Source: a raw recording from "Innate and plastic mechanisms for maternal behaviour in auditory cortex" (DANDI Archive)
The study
Mouse pups away from the nest emit ultrasonic distress calls, and virgin females can learn to retrieve them while co-housed with a mother and litter. The authors imaged calcium in excitatory or inhibitory auditory cortex neurons of female mice during pure tones, recorded pup calls and tempo-morphed calls, to ask how much of the sensitivity to calls is innate and how experience and oxytocin shape it.

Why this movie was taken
It belongs to the set from pup-experienced (co-housed) virgins, here mouse EV123 (C57BL/6), right auditory cortex in vivo, excitatory neurons. Pup calls with changed inter-syllable intervals were played. The session name includes j6a, listed as a prototype call; its numbers are not explained. Sound times are not stored, so no brightness change can be tied to a given sound. Two-photon imaging of a calcium indicator (type not recorded); a cell brightens as calcium rises with firing. One grey panel, 3.9 frames per s, 0 to 58.62 s, an excerpt (raw frames 939-1172 of 1860). A centred 5-frame running mean (1.3 s) blurs fast events; 1.1 px smoothing; fixed contrast; no motion or bleaching correction. Fine flickering grain is photon noise. Scale not recorded; the picture may be rotated or mirrored. It was not chosen for its content and may be uneventful.

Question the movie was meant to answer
Which excitatory neurons, if any, change in brightness while tempo-morphed pup calls are played, when, and how alike are they?

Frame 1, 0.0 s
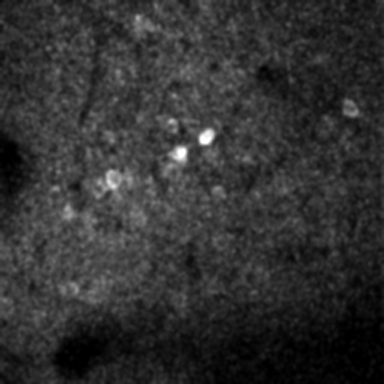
Excitatory neurons in the auditory cortex of a pup-experienced virgin female lie here in a felt of dendrites and axons, the neuropil. When sound-driven input from thalamus and neighbouring cortex makes such a neuron spike, calcium enters through voltage-gated channels, binds the indicator and brightens the cell; pumps then clear it, typically over a second or so. In other work, single-unit responses to pup calls grew during co-housing, with oxytocin neurons promoting the change, but that was in the left auditory cortex (PMC8387235); this field is in the right. Here the calls' inter-syllable intervals are altered, testing which cells tolerate a changed tempo.

At this moment most neurons are probably near resting calcium, since few somata stand out from the dim, grainy neuropil. Several, including one left of centre and one far to the right, appear as rings because the indicator fills cytoplasm but is kept out of the nucleus, as expected of healthy cells. Two neighbouring central somata are far brighter and filled throughout. They could be firing strongly, but indicator that has entered the nucleus, as in overexpressing or unwell cells, would look similar; only a later rise or fall can separate these. The dark patches at the left and lower edges and the thin dark streak are probably blood vessels, which hold no indicator and shadow the tissue beneath.

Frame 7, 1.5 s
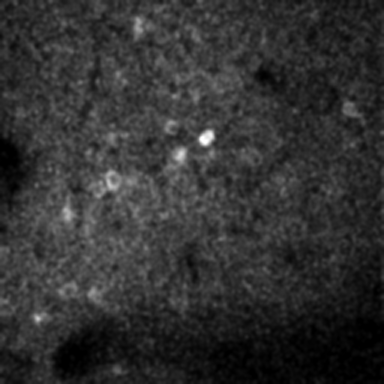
The lower-left neuron of the bright central pair is probably clearing calcium after a bout of firing that began before this excerpt. Its soma dims steadily from about 0.5 s and is clearly fainter by 1.5 s, a pace that fits pumps and exchangers removing calcium while the indicator unbinds, though the running mean stretches the fall. This favours activity over permanent nuclear filling in this cell. Its upper-right partner stays bright, so it is either still firing or holds a constant high signal; it is near the display's ceiling, which could hide a modest change.

A small structure near the dark patch at the lower left switches on as the bright cell fades: it is absent at 1.0 s, distinct by 1.3 s and brighter at 1.5 s. A fainter one beside the lower vessel begins to rise at the same time. Both are probably small profiles of neurons or dendrites taking in calcium, and their near-coincidence could mean shared input. The ring-shaped neurons flicker in outline, but no more than photon noise would produce, so they give no sign of firing. The field as a whole shows no shared rise.

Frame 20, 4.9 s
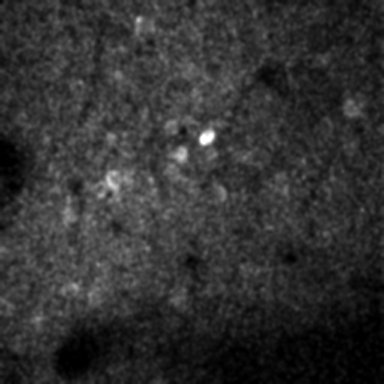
The small structure near the lower-left vessel completes a brief calcium transient. It peaks near 2.3 s, several-fold above its usual level, falls steeply by 3.1 s and leaves a faint glow until 4.9 s, the lopsided time course expected when calcium enters quickly and is then pumped out. The fainter structure beside the lower vessel peaks a little earlier, near 1.8 to 2.0 s, and is back to rest by about 3.1 s. Two separate sites active within half a second suggest common input or network drive, although one coincidence proves little.

The lower-left neuron of the central pair has finished its decline. It fades a little more until about 3.6 to 4.4 s, then regains some signal by 4.9 s. A falling transient settling toward baseline explains the first part; the slight recovery could be a few new spikes. The partner also brightens slightly over the same half second, so a small movement of the tissue could have lifted both together. The partner otherwise stays near the display ceiling, which leans toward constant high indicator, though sustained firing remains possible. The other somata, including the faint rim below and right of the pair, change too little to read as activity.

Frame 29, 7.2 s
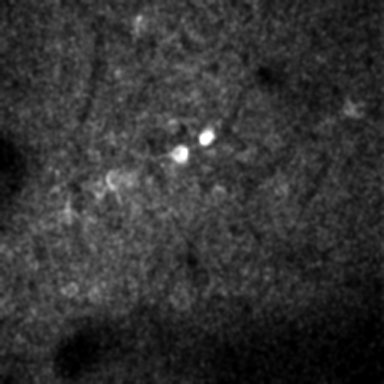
The lower-left neuron of the central pair has most likely just fired a burst. Its soma is still dim at 6.7 and 6.9 s but near the display ceiling by 7.2 s, a jump that fits calcium rushing in through voltage-gated channels with a volley of spikes. Because each picture averages neighbouring moments, the true onset may lie up to half a second later, but the rise itself must be very fast and very large. A thin process, probably a dendrite, lights up alongside it, perhaps because spikes spread back into it, or simply because its indicator is now bright enough to see. The signal is strongest in a crescent beside a dimmer area, probably the nucleus, arguing against indicator filling the whole cell.

Before this, the soma and its bright partner both gained a little signal, most clearly near 5.6 s, and then the burst cell eased back. That shared rise could be weak firing in both or a small tissue movement. Movement cannot explain the burst itself, since neighbouring ring-shaped neurons, vessels and the partner hold their places and brightness as it occurs. No other soma clearly joins at the onset, so this looks like one cell's response or spontaneous firing.

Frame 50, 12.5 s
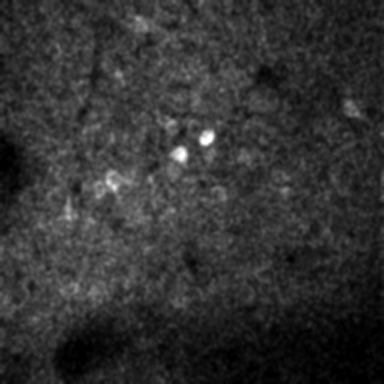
The lower-left neuron of the central pair completes its calcium surge, recovers quickly and then probably fires again. The surge is largest at about 8.2 s, when the whole soma is at the display ceiling and the process beside it is clearest. Signal at the soma's edge, which is not saturated, loses half of its surge in roughly a second and a half and is close to its pre-burst level by 10.8 s. It then climbs a little from 11.3 s and stays raised until about 12.3 s, while the process, gone by 10.2 s, faintly reappears near 11.5 to 12 s. Soma and process rising together fit a second, smaller volley of spikes better than one long tail of clearance. After the first surge the process fades somewhat faster than the soma, perhaps because a thin dendrite, with more membrane per volume, clears calcium sooner, or because its weaker signal sinks into the neuropil first.

A tiny spot in the neuropil well below the pair brightens between about 7.2 and 8.7 s, strongest at 8.2 s. It may be a process with a brief calcium rise driven by the same input, but the averaging means it could have lasted only a fraction of a second. The partner shows no matching surge, and no other soma clearly shares the burst.

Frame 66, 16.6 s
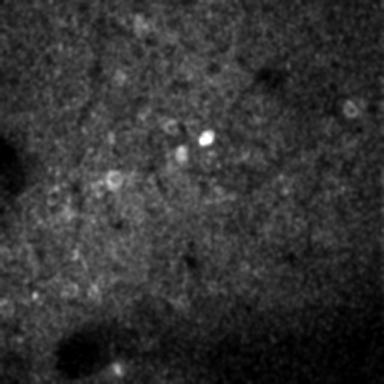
The lower-left neuron of the central pair finishes recovering: its soma drops from 12.5 to about 13.6 s, ending the small second rise, and then sits at the level it held before the burst. It remains visible against the neuropil, but that is now its ordinary signal rather than a calcium tail, so pumps and exchangers have cleared the load within about six seconds of the burst's onset. A slight rise near 15.9 s may be a few further spikes.

A new group of structures becomes active at the end. The one beside the lower vessel starts to brighten at about 15.4 s and reaches a strong peak by 16.6 s, most likely a soma or dendrite with calcium entering. About a second after it starts, two more appear together at 16.4 s: a round spot at the far lower left and an elongated one between it and the lower-left soma. Their joint onset suggests two processes of one neuron, or two cells sharing input. The vessels and nearby ring-shaped neurons look the same before and after, so a shift of the imaging plane is an unlikely cause.

The partner stays near its ceiling, and most somata show no shared response.

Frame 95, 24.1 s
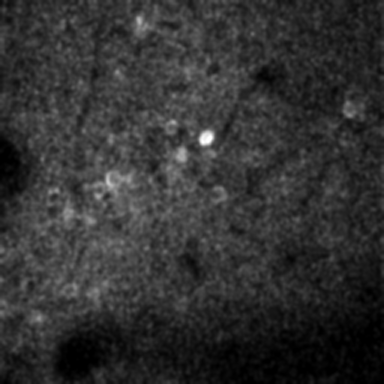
Three structures in the lower-left neuropil run through calcium transients. The round spot and the elongated spot that appeared together peak together near 17.2 s and have faded by about 18.4 s. The structure beside the lower vessel, which peaked at 16.6 s, falls more slowly, to about half by 18 s and nearly to rest by 20.5 s. A quick rise followed by a slower fall is what calcium entry and pumping produce, and the surrounding rings and vessel shadows do not change with them, so firing is a better explanation than focus. The elongated spot brightens again, almost as strongly as before, near 21.2 s and is gone by 22 s, this time with the round spot barely joining. The two are therefore closely linked but not identical, as two branches or two connected cells might be.

The lower-left neuron of the central pair has no second large surge. Its soma makes a small rise between about 19 and 20.2 s, perhaps a few spikes, and then settles lower than before by 24.1 s. Its partner stays very bright and still gives no clear transient. The ring-shaped neuron to the left has a briefly brighter centre near 18 s, a weak candidate at most. Most neurons do not join.

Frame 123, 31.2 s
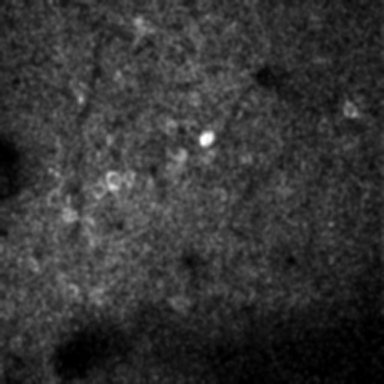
The linked pair of small structures at the lower left fires together again. The round spot rises from 24.6 s, peaks near 25.9 s and is gone by 27.1 s, and the elongated spot brightens more weakly in step with it, peaking within a quarter of a second. A repeat of the joint flash of 17 s makes two branches of one neuron, or two strongly coupled cells, more likely than chance, and argues against a process simply crossing the plane. The structure near the lower-left vessel also shows a weaker rise around 24.3 s.

A different neuron joins later. The soma midway between the bright partner and the right edge, normally lost in the neuropil, rises from about 28.4 s, is clearest at 29.4 s and is faint again by 31 s, as expected of a modest calcium transient.

The lower-left neuron of the central pair has returned close to resting calcium, some 20 s after its burst began, with no new surge. Its partner remains near the display ceiling for yet another interval, so constant high indicator now seems likelier than firing, though saturation still hides modest changes. A spot beside the upper-left thin vessel appears only at 31.2 s, too late to judge. No shared population response is visible.

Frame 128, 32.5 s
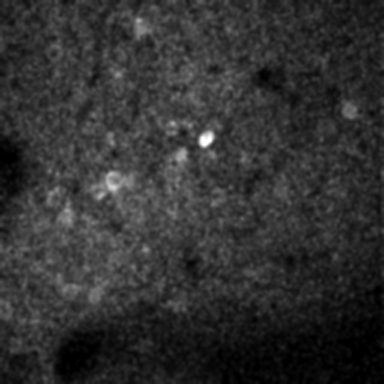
The sampled neurons show no clear new calcium transient over this second or so; most are resting. The spot beside the upper-left vessel, bright at 31.2 s, fades to background by about 32.0 s. That could be a brief rise in a dendrite or other process, or a momentary view of one lying just outside the plane.

The far-right neuron looks more like a filled disc than a ring at 32.5 s, the lower-left soma looks more triangular, and the burst neuron shrinks from a hook to a compact oval. None of these changes exceeds what photon noise does to cells this dim, and total brightness stays level, so they report neither firing nor a clear change of depth. For the same reason the hook's dark middle should not be read as the nucleus.

The burst neuron is therefore still near rest, and the bright partner remains near the ceiling.

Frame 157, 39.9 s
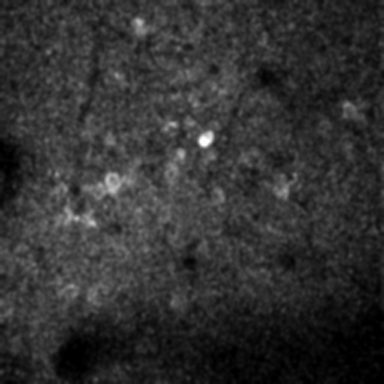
After several quiet seconds, activity returns in separate places. The structure beside the lower vessel has another calcium transient: it rises from about 36.4 s, is broad and bright between 37.1 and 37.9 s, and fades through 39 s. Firing at the same site as at 16.6 s, with the same fast rise and slower fall, supports a neuron or its dendrite that is active now and then.

At the end two more sites light up within half a second of each other. The soma midway between the bright partner and the right edge, at background until 39.2 s, is distinct by 39.4 s and shows a curled process at 39.9 s, as when calcium fills soma and dendrite together. It had a similar rise near 29.4 s. From 39.7 s the lower-left soma brightens on one side into two linked patches. Near-simultaneous firing, perhaps from shared input, would explain this. A faint ring also appears below the burst neuron by 39.9 s, too weak to judge.

A small movement of the tissue could add to what is seen, but the vessels stay steady and would not by themselves brighten these two sites. The burst neuron stays near rest, the partner near the ceiling, and most cells do not join.

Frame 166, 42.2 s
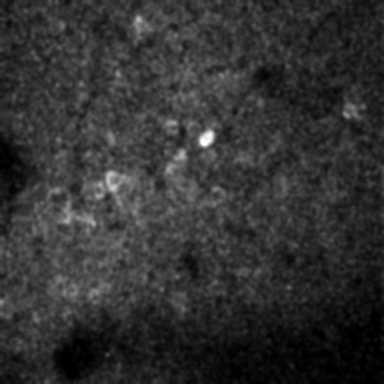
A short-lived cluster of calcium transients passes through this patch. The soma between the bright partner and the right edge peaks first, at about 40.2 s, with its processes visible, and is back near background by 41.2 s. A process beside the lower-left soma sharpens into a bright rod from about 40.4 to 41.0 s, then fades by 41.5 s to a faint line that lingers. A tiny spot below the first soma peaks near 40.7 s and is gone by 42 s. Calcium entering these sites and being cleared within a second or so fits all three, and their overlap suggests input shared by a few cells or fibres rather than by the whole population.

The rod stays in one place, joined to the lower-left soma by a beaded line, while the soma itself hardly brightens. This fits a local rise in a dendrite, or a process of another cell passing by. A slight shift of the tissue cannot be excluded at this moment, but no vessel or ring-shaped neuron changes enough to produce the rod.

The burst neuron has a faint patch at its side by 41.5 s without brightening itself, so it is probably still near rest. The partner remains near the ceiling, and most cells do not join.

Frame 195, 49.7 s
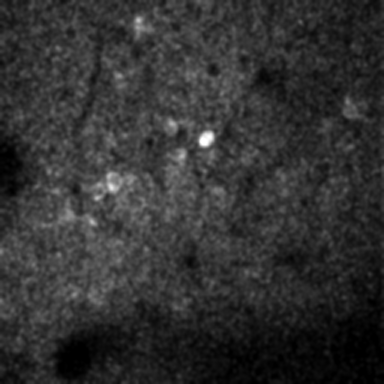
The neuron near the top edge fires. Its compact upper part starts to brighten at about 44.8 s, peaks near 45.7 s at more than twice its usual signal above neuropil, and falls most of the way back by 47.1 s. The rest of the soma and a thin process descending from it brighten in step. Calcium entering through voltage-gated channels during a volley of spikes, and reaching a dendrite as well as the soma, would look like this. Other cells and the vessels do not change with it, and nothing comparable happened in this neuron over the preceding 44 s, so a change of focus is an unlikely cause. Why one compact part is so much brighter than the rest is unclear; it may be cytoplasm beside the nucleus, or a second small cell lying against it.

The process beside the lower-left soma fades by 43.5 s, reappears weakly near 46.1 s and brightens a little again by 49.7 s, perhaps small repeats of its earlier rise. The burst neuron holds a modest signal without a surge and is probably still at rest. The partner stays near the ceiling. No event is shared across the field.

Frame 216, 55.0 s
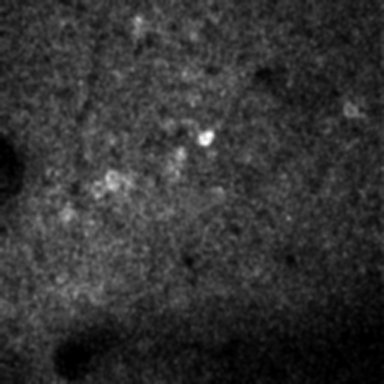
The linked pair of small structures in the neuropil below the lower-left soma has another joint calcium transient. Both are near background at 52.5 s, rise together from about 52.7 to 53 s, peak near 53.8 to 54.0 s and are gone by 55.0 s, the outer one slightly ahead. They flashed together in the same places near 17 and 26 s, so repeated coupled firing, as two processes of one neuron or two cells with common input, is now much likelier than tissue movement, which would also have altered the ring-shaped neurons around them.

The top neuron fires a second time as well. Its compact part rises at about 50.2 s, peaks near 50.9 s and is back to its usual level by 52.2 s, nearly as strong as its transient near 45.7 s. Two such events five seconds apart make spiking a sound reading of both, though whether any call triggered them is unknown.

The burst neuron shows no second surge. The bright partner has a dimmer middle within a brighter rim near 51 s and again at 55.0 s, which could be an indicator-poor nucleus and weakens the idea of a filled one. Most cells do not join.

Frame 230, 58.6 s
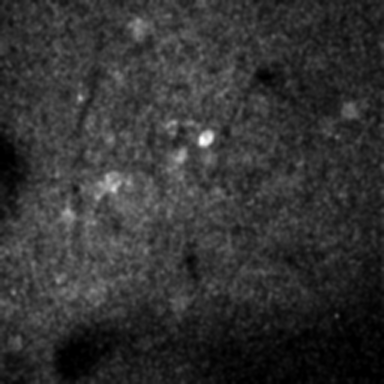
The excitatory neurons end the excerpt quietly, with no clear new burst. The burst neuron stays modest and probably near rest, the top neuron is back at its usual level, and the linked pair at the lower left stays dark. The left ring-shaped neuron and the far-right one look more filled by 58.6 s, but cells this dim vary that much from photon noise alone, so this is weak evidence of movement and no evidence of firing.

The spot beside the upper-left vessel returns from about 57.6 s where it lay at 31.2 s, so it is probably a fixed process that comes and goes, either with small calcium rises or with its depth. The partner's dim interior is visible again by 58.1 s, supporting an indicator-poor nucleus, though its constant brightness remains unexplained.

Across the excerpt, the surge near 7 s is by far the largest event, but not the only firing. The top neuron at about 45.7 and 50.9 s, the soma between the partner and the right edge at 29.4 and 40.2 s, the structure beside the lower vessel at 16.6 and 37.4 s, and the paired small structures at about 17, 26 and 54 s were also active. Such sparse activity could be call-evoked or spontaneous; without sound times, tempo tuning cannot be judged.

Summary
Excitatory auditory cortex neurons turn spikes into brief calcium rises: voltage-gated channels admit calcium, the indicator binds it, and pumps and exchangers clear it. Over 58.6 s in this pup-experienced female, the patch was sparsely active, and one neuron gave by far the largest event. The lower-left cell of the central pair was bright at 0 s and faded over about two seconds, probably recovering from earlier firing. It surged between 6.9 and 7.2 s, was largest at about 8.2 s with a process lit beside it, was nearly recovered by 10.8 s, rose slightly again at 11.3 to 12.3 s and was back to its earlier level by 13.6 s. Its partner stayed near the ceiling throughout, so its firing cannot be read. Smaller transients came at other sites: near the lower-left vessel at 2.3 s; beside the lower vessel at 16.6 and 37.4 s; in a soma between the partner and the right edge at 29.4 and 40.2 s; in a process beside the lower-left soma at 40.7 s; and in the top neuron at 45.7 and 50.9 s. Two small structures at the lower left flashed together at about 17, 26 and 54 s. The ring-shaped neurons showed little change beyond photon noise. The population showed no shared rise.

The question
The movie answers which cells change and when, but not why. The strongest is the lower-left neuron of the central pair: compare 6.7 with 7.2 s for the rise, and 8.2, 10.8 and 13.6 s for the fall. A handful of other somata and processes have brief, smaller transients at different times, so activity is sparse and mostly unlike from cell to cell; the exceptions are the linked pair and a short cluster of three sites at 40 to 41 s. Sparse activity is usual here: in awake rat auditory cortex, a sound typically drives fewer than 5% of neurons strongly at any instant (PMC2214813). Small responses could be lost in photon noise or averaging, and saturation hides changes in the partner. Without sound times, none of these events can be tied to a call. What appears to be the same neuron, identified by its bright partner and the vessels, also had a burst of several seconds while pure tones were played in another recording, so such bursts are not specific to pup calls. The events cannot reveal tempo tuning, nor can this mouse alone show an effect of co-housing.

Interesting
1. The two small structures at the lower left brighten together three times, far more closely than chance alignment would give, yet the elongated one also brightens nearly alone at 21.2 s. They may be branches of one neuron, one of them receiving an extra local input, or two coupled cells. Confidence is high that they are linked and low on how. A volume image tracing the processes, or single-cell labelling, would test this.

2. The partner is persistently bright here and in two other recordings of apparently the same field, yet often has a dimmer interior. It may carry high indicator in its cytoplasm, fire tonically or be unhealthy; an indicator-poor nucleus argues against complete nuclear filling. Confidence is low on the cause. Lower-gain imaging, a calcium-independent marker and targeted recording would separate these.

3. The burst neuron's process reappears faintly with the small second rise of the soma near 11.5 s. This suggests a second volley of spikes rather than one slow decay. Confidence is moderate, since both signals are small. Unsaturated, unaveraged imaging with cell-attached recording would settle it.

